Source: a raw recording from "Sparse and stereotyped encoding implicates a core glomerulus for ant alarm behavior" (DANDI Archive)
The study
The authors image odour-evoked calcium signals in the antennal lobe, the brain's first smell centre, of living clonal raider ants (Ooceraea biroi). They ask how alarm pheromones are represented across its glomeruli, and how alike this is between individuals.

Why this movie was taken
It is one of many recordings in the unilateral alarm pheromone set; others use other pheromones, general odorants or paraffin oil (negative control). A worker 97-104 days into adulthood, expressing GCaMP6s in olfactory sensory neurons (ObirOrco-QF2, 15xQUAS-GCaMP6s; also ie1-DsRed), received the alarm pheromone 4-methyl-3-heptanol (3%) from 2.3 to 7.3 s. Right antennal lobe; up is lateral, right is anterior, but the picture may be rotated or mirrored. Two-photon maximum projection of 8 of 33 planes, 15 µm apart, 35-140 µm deep; 40 volumes over 0-47.18 s, about 1.2 s apart; 0.385 µm per pixel. Left: fluorescence, dim planes brightened. Right: largest dF/F among planes against the first two volumes, black 0% or less to white +173%; falls are not shown. Sideways movement was corrected per plane; depth drift and bleaching were not. Movement or drift can cause speckle, patches or bright edges at right. Projection hides depth.

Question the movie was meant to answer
Does fluorescence in the antennal lobe change around the odour pulse and, if so, where, when and for how long?

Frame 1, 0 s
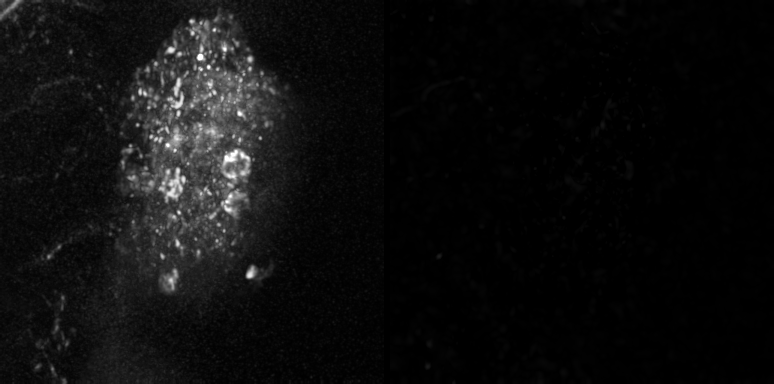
The antennal lobe is waiting for odour, with its receptor axons at resting calcium. Olfactory sensory neurons in the antenna send axons here, and in insects generally those sharing a receptor converge on the same glomerulus, where they synapse onto projection neurons and local interneurons. An odour that opens the receptor-Orco channels makes these neurons fire. Calcium then enters their terminals through voltage-gated channels, and GCaMP6s brightens. The sensor is in the sensory neurons, so the movie reports input to the lobe, not the projection-neuron output.

The 4-methyl-3-heptanol pulse, due at 2.3 s, will test which glomeruli receive alarm input: a few dedicated ones or a broad combination.

Resting GCaMP6s already outlines the dense, punctate neuropil, probably axon branches and terminals from many glomeruli stacked in the projection. A few glomeruli stand out as bright rings or clumps, as if terminals are concentrated at their rims. That brightness could reflect more sensor, more axons or higher resting calcium, so it does not identify responders. The dF/F map is almost empty, with only faint specks and no glomerulus-shaped rise. This volume is half of its own baseline, however, so near-zero change is expected and does not show that the neurons are silent.

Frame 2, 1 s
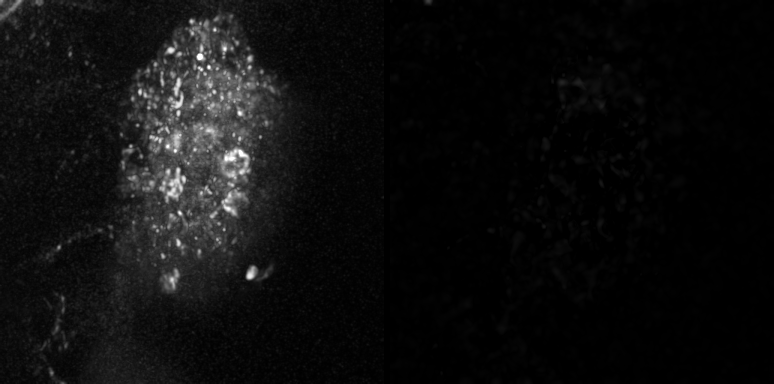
The sensory terminals remain at rest, as expected about a second before the pheromone is due. The same ring-shaped and clumped glomeruli keep their outlines and nearly their brightness, and no glomerulus brightens as a unit, so there is no sign of a large spontaneous burst of receptor input.

The dF/F map carries only faint, thin flecks, but a few belong to recognisable structures: a branched, axon-like streak toward the lateral end of the lobe and a compact spot at its end gain a little signal, and a bright fragment of tissue at the field's edge, well outside the lobe, brightens clearly. Neuropil and unrelated tissue changing together probably reflect the lobe starting to shift slightly in depth, perhaps from the living ant's movements, rather than calcium entering those axons. The pheromone has barely been switched on by the end of this volume, so it is unlikely to be the cause.

This volume completes the two-volume baseline, so its dF/F is again held near zero by construction. The resting state therefore rests on just two samples, and low-level spontaneous firing could go unseen. A convincing odour response should fill a glomerulus and outlast this flicker.

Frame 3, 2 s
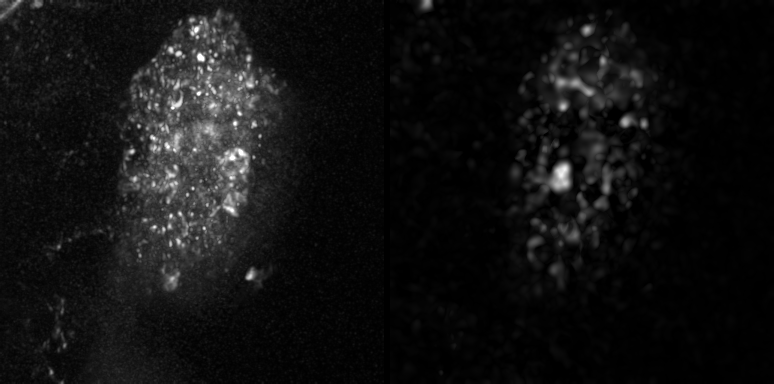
The antennal lobe has probably moved in depth just as the pheromone is due, so this first change cannot yet be read as receptor input. The dF/F map now carries scattered rises throughout the neuropil, and one glomerulus-sized patch stands out, but it coincides with the clumped glomerulus that looks dimmer and less defined in the fluorescence. A rise in one plane with a loss in another is what terminals shifting between planes would produce. The ring-shaped glomerulus has also changed outline, as have axons and a bright body outside the lobe, which odour-driven calcium would not explain. The ant may have moved, spontaneously or when the airflow switched.

A genuine early response could still be hidden here, since this volume falls at about odour onset, when the pheromone may barely have reached the antenna and GCaMP6s would only be starting to brighten. A real response should build in the same glomerulus over the next volumes and fade after the pulse, whereas a shift should persist or reverse together with the surrounding tissue.

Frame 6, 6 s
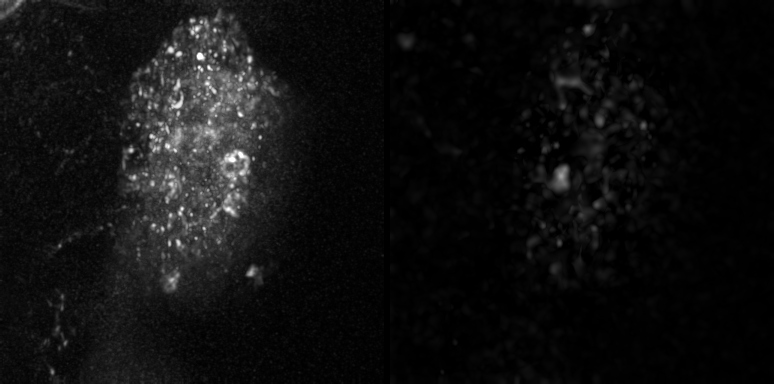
The lobe appears to be settling back toward its starting depth while the pheromone is still on, and most of the apparent activity goes with it. Scattered rises and a branched, axon-like streak faded slightly through 5 s, then fell together by 6 s. At the same time the ring-shaped glomerulus regained its outline and the bright body outside the lobe dimmed. Receptor input stopping at once across unrelated structures mid-pulse is less likely than tissue moving back.

The glomerulus-sized patch behaves a little differently: it holds its place and shape, weakens steadily, and is now the strongest rise left. It could be incomplete realignment, or sensory terminals whose calcium rose quickly at onset and is declining as receptors or firing adapt. My earlier demand that a response must build was too strict, since a 1.2 s volume could catch a fast onset near its peak. No second glomerulus clearly emerges, so broad, strong input is not evident.

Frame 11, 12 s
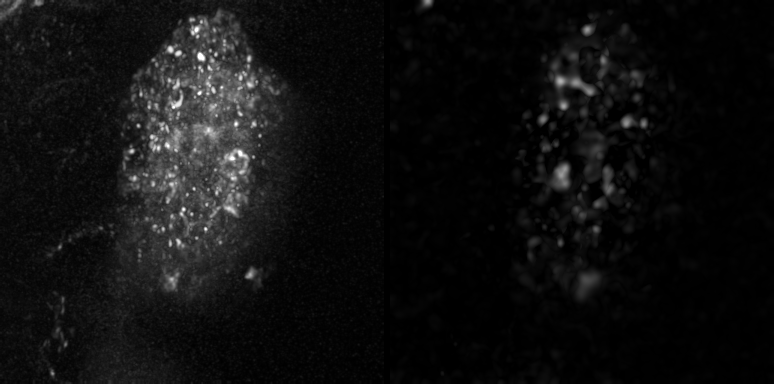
One glomerulus now probably receives the alarm input, while the rest of the lobe shifts. At the lower (nominally medial) edge, a diffuse, glomerulus-sized area about 10 µm across stays flat through 7 s, rises at 8 s, when most other signals are lowest, and reaches a plateau of roughly 35% dF/F at 10-12 s. The fluorescence brightens there too, with no outline moving in and no change in the dim tissue beside it. In another trial of this ant with the same odour, this place also rises at 8 s although the lobe is then in a different state of displacement; with 48% 4-methyl-3-heptanone it does not rise. Sensory terminals responding to 4-methyl-3-heptanol explain this better than movement. The onset about 6 s after the valve opens suggests slow odour arrival or weak, slowly building receptor drive at 3%. Other clonal raider ants have a glomerulus, PGa, that does not respond to the ketone (PMC11265976); whether this is the same one is a guess.

The earlier patch behaves differently. It almost vanishes by 8 s together with the branched, axon-like streak, and both jump back at 11 s with scattered specks, while the ring-shaped glomerulus loses part of its outline again. Receptor adaptation would not make a glomerulus rebound in step with unrelated structures, so my 6 s suggestion that this patch might be an adapting odour response now looks unlikely. The lobe has probably moved again.

A smaller spot beside the bright glomerulus next to the ring also strengthens from about 10 s. It could be weak input to a second glomerulus, but shifting puncta lie close by.

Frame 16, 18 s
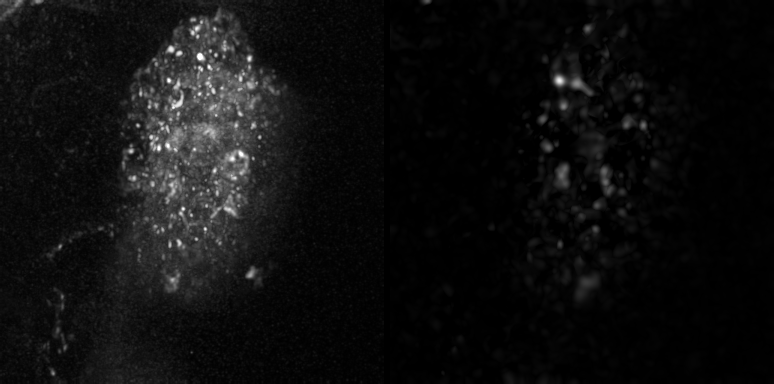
The glomerulus at the lower edge keeps much of its calcium signal about 11 s after the pulse, while the lobe around it still moves in depth. Its dF/F eases only gradually and is about 70% of its peak at 18 s, without following the sharp drop of the shifting structures at 15 s. That supports receptor input over displacement. GCaMP6s decay after a brief burst would hardly last this long, so its sensory neurons probably keep firing, perhaps because odour lingers on the antenna or leaves the tubing slowly. A slow fade is not unusual here: in this ant's 4-methyl-3-heptanone trial, strongly responding glomeruli take more than 10 s to lose half their signal.

The patch I followed earlier, the branched streak and many specks peak around 11-13 s, drop together at 15 s and partly recover by 16 s. Receptor axons of different types would be unlikely to change input in such close step. The central patch dips and returns with them, so it belongs to the shift as well. The smaller spot beside the bright glomerulus next to the ring peaks near 13 s and weakens only partly, which keeps a second, weaker input possible.

One compact spot at the end of the streak brightens from 16 to 18 s while the earlier patch weakens. It is smaller than those patches, so it is probably an axon swelling entering a plane, or spontaneous local calcium.

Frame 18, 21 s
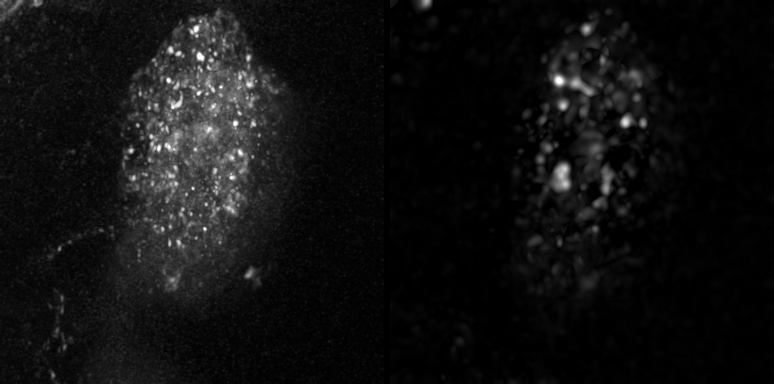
The antennal lobe probably shifts in depth again, more strongly than at 18 s and almost 14 s after the pheromone ended. The patch I have followed since onset regains strength over two volumes, and specks, the branched streak and several small round swellings rise with it. Meanwhile the ring-shaped glomerulus loses much of its rim between 18 and 21 s, leaving an arc and scattered puncta. Tissue at the field's edge, well outside the lobe, also brightens on the dF/F map. A late wave of receptor input would not be expected to reach these unrelated structures together, or to dissolve a glomerulus's rim.

The compact spot at the end of the streak brightens further while its neighbours catch up, which weakens my 18 s suggestion of local spontaneous calcium there.

The glomerulus at the lower edge does not take part. Its dF/F goes on easing, to a little under two thirds of its peak, while the shift index of the lobe roughly doubles. Terminals carried by the same movement should have changed with the rest, so this steady decline fits calcium clearing as input from the odour wanes.

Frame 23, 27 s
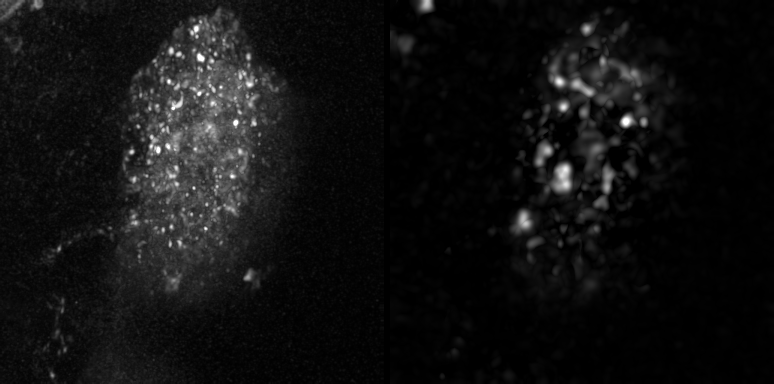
A small group of sensory terminals may fire spontaneously about 15 s after the pheromone ended. At the lobe margin, where the thin outside process meets the neuropil, a compact, roughly glomerulus-sized rise is faint at 22 s, strong by 23-24 s and slightly weaker by 27 s. New puncta appear there in the fluorescence too, while the patch followed since onset, the branched streak and the round swellings change little. A fast local rise with a slower decline is what a burst of calcium reported by GCaMP6s would look like, and it is more isolated than any earlier change.

The delay makes a direct response to 4-methyl-3-heptanol unlikely, though lingering odour cannot be excluded. Local movement is a serious alternative: tissue outside the lobe also gains signal from about 24 s, and the process beside the margin looks more diffuse by 27 s. The long plateau elsewhere suggests that most of the lobe has settled at a new depth. If calcium is responsible, this patch should fade while that plateau persists.

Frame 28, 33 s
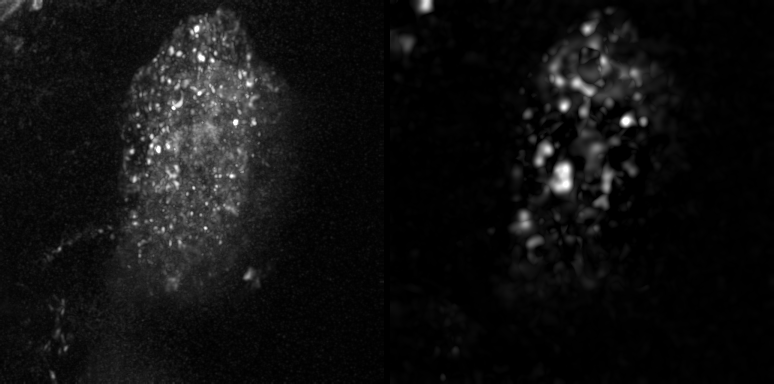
The sensory terminals at the lobe margin lose signal while the rest of the lobe holds its plateau, which is what I said a local calcium event should do. Their patch falls gradually from 27 to 33 s, by about a fifth, and its puncta become harder to pick out, whereas the patch followed since onset, the branched streak and the round swellings stay as bright or slightly brighter. A whole-lobe depth shift therefore cannot explain the fade alone.

That keeps spontaneous or late firing possible, but not established. GCaMP6s usually clears within seconds, so a fall this slow would need firing that tapers off, yet odour responses of this ant do fade that slowly in other trials. In a second trial with this pheromone the same margin also brightens late, at about 16 s, and then fades while the lobe stays displaced. Its rise coincides with a shift in both trials, so local tissue sliding and relaxing remains a good explanation; here a neighbouring crescent of neuropil gains a little signal as the patch loses it.

The glomerulus at the lower edge, the likely pheromone responder, is down to about a third of its peak. The plateau elsewhere, some 25 s after the pheromone ended, fits a lasting displacement better than prolonged receptor input.

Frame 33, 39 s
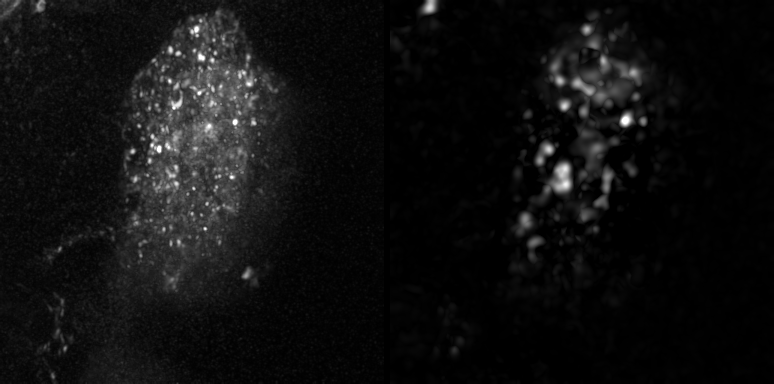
The glomerulus at the lower edge has almost returned to its starting level, about 32 s after the pheromone ended. Its terminals have probably cleared the calcium that the odour brought in. No other sensory terminals show a new burst of input.

Most of the lobe still holds its plateau. The patch followed since onset, the branched streak and the round swellings keep their positions and relative strengths, with the patch perhaps slightly weaker by 39 s. Receptor firing would rarely stay this fixed across unrelated structures, so a lasting displacement remains the better reading. The ring-shaped glomerulus stays faint and broken, which also fits tissue that has not come back.

The marginal patch loses about another fifth of its signal, at much the same pace as over the previous six seconds. Tissue at the field's edge loses a little dF/F over the same time, so creeping tissue or tapering calcium could each explain the fade.

One diffuse, glomerulus-sized area toward the lateral end of the lobe strengthens slowly through 38-39 s. Its timing gives no link to the odour, and slow drift probably explains it, though local spontaneous calcium cannot be excluded.

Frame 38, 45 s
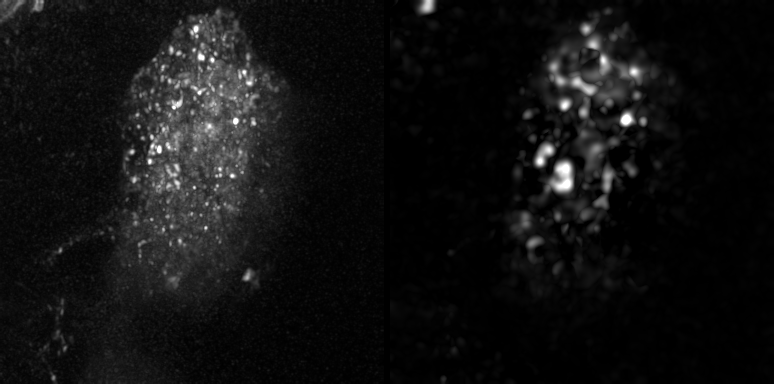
The sensory terminals still show no separate burst of input almost 38 s after the pheromone ended, and the lobe keeps creeping around its displaced position. The patch followed since onset regains strength by 42-45 s, so the slight weakening I noted at 39 s was not a decay of calcium. Over the same seconds the lower outside process thins and the ring-shaped glomerulus stays broken. Opposite changes in unrelated structures fit terminals moving through the imaged planes better than receptor firing.

The marginal patch fades a little further, unevenly, while its neighbours hold, which either tapering calcium or local relaxation would allow. The diffuse lateral area only fluctuates instead of building, weakening the case for spontaneous calcium there.

The glomerulus at the lower edge stays near its starting level apart from small fluctuations. It is therefore the one site that rose after the pulse and came back down while the displacement persisted. That is what a single, modest input from 4-methyl-3-heptanol would look like. Weaker input elsewhere could still be masked by motion, and most planes are not shown.

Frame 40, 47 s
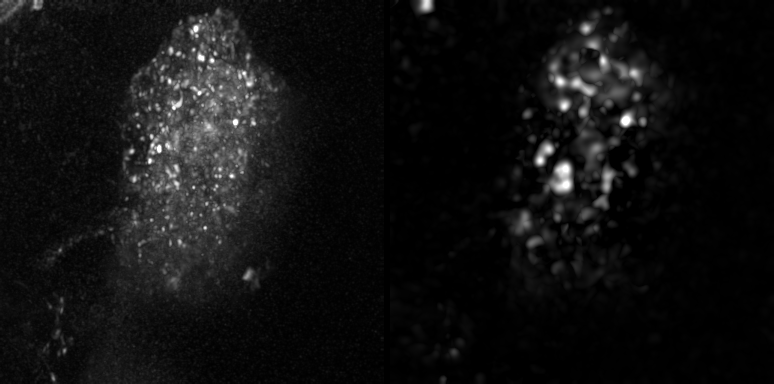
The sensory terminals end the recording, almost 40 s after the pheromone stopped, without a new burst of input filling a glomerulus. The patch followed since onset, the branched streak and the round swellings keep nearly the same strength, as they have through most of the plateau, and the diffuse lateral area does not build. The compact spot at the streak's end brightens again at 46 s, which could be a swelling moving into a plane or local spontaneous calcium.

By 47 s, faint arcs and specks appear across the lower part of the lobe and along the separate process outside it, while the marginal patch stops fading and its edges spread slightly. Neuropil and an outside process changing together point to another small tissue shift, which also weakens the idea that the marginal patch was simply clearing calcium.

Over the whole trial, displacement dominates these eight planes, but one glomerulus at the lower edge rose at 8 s, peaked at 10-13 s and faded by about 38 s independently of it. The same place rose at the same time in this ant's other 4-methyl-3-heptanol trial, so it is probably an odour response. A paraffin-oil trial would be needed to exclude a response to the valve or air stream.

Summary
Olfactory sensory neurons carry odour signals from the antenna into glomeruli of the antennal lobe. Their firing lets calcium into the axon terminals, where GCaMP6s reports input to the lobe rather than its output. At 0-1 s the terminals outline ring-shaped and clumped glomeruli without a collective rise. Around pheromone onset, at 2 s, scattered terminals and one glomerulus-sized patch gain dF/F while the clumped glomerulus dims. These rises weaken by 6 s and nearly vanish by 8 s, but return together at 11-13 s, dip at 15 s and strengthen again by 21 s. The ring-shaped glomerulus loses much of its rim by 21 s and is barely recognisable at 47 s. Terminals moving through the imaged depths probably explain these changes, which form a plateau from about 21 s to the end. One glomerulus at the lower (nominally medial) edge behaves differently: it rises at 8 s, holds a plateau at 10-13 s and fades slowly, whatever the rest of the lobe does. It is probably the pheromone response. A patch at the lobe margin rises late, at 22-24 s, and slowly fades.

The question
Yes, fluorescence changes, but most of the change is movement. The scattered rises and the strong patch that begin near 2 s come and go with the shift and are strongest long after the pulse ended at 7.3 s, so they are not assigned to the odour. One glomerulus, about 10 µm across at the lower edge, probably does respond. It is flat to 7 s, rises at 8 s (about 6 s after the valve opens and 1 s after it closes), peaks near 35% dF/F at 10-13 s, halves by about 23 s and is near its starting level by 38 s. The same place rises at 8 s in a second 4-methyl-3-heptanol trial of this ant, but not in its 4-methyl-3-heptanone trial. A smaller spot beside the bright glomerulus next to the ring, peaking near 13 s, may be a second, weaker input. No paraffin-oil trial was compared. A two-volume baseline, hidden falls, motion and 25 unseen planes could conceal further responders.

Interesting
First, the likely response is sparse, fits an alcohol-sensitive input and outlasts the pulse by many seconds. In clonal raider ants few glomeruli respond to alarm pheromones, and one, PGa, does not respond to 4-methyl-3-heptanone (PMC11265976). I am fairly confident that this glomerulus responded, but its identity is a guess. Repeated trials with both pheromones and paraffin oil, matched to landmarks in depth, would test it; measuring odour at the antenna would separate lingering odour from prolonged firing.

Second, sensory terminals outline some glomeruli as rings at 0 s. Their axons may occupy the rim and leave the core to other neurites; in honeybees, sensory axons stained from one sensillum type stay mainly in the outer region of a glomerulus (PMC4148592). I am moderately confident of the rim pattern, but not of its cause. Co-labelling sensory axons, projection neurons and synapses in fixed lobes would test it.

Third, the tissue shift has already begun faintly in the volume at 1 s, just before or as the valve opens, and is large by 2 s. The pheromone is therefore an unlikely trigger for its start, though it could have added to it. Filming the body and antennae during randomised pheromone, paraffin-oil and blank pulses would test whether alarm odour triggers movement. The late patch at the margin could be spontaneous or delayed input or local displacement; a calcium-insensitive reference marker would separate these.

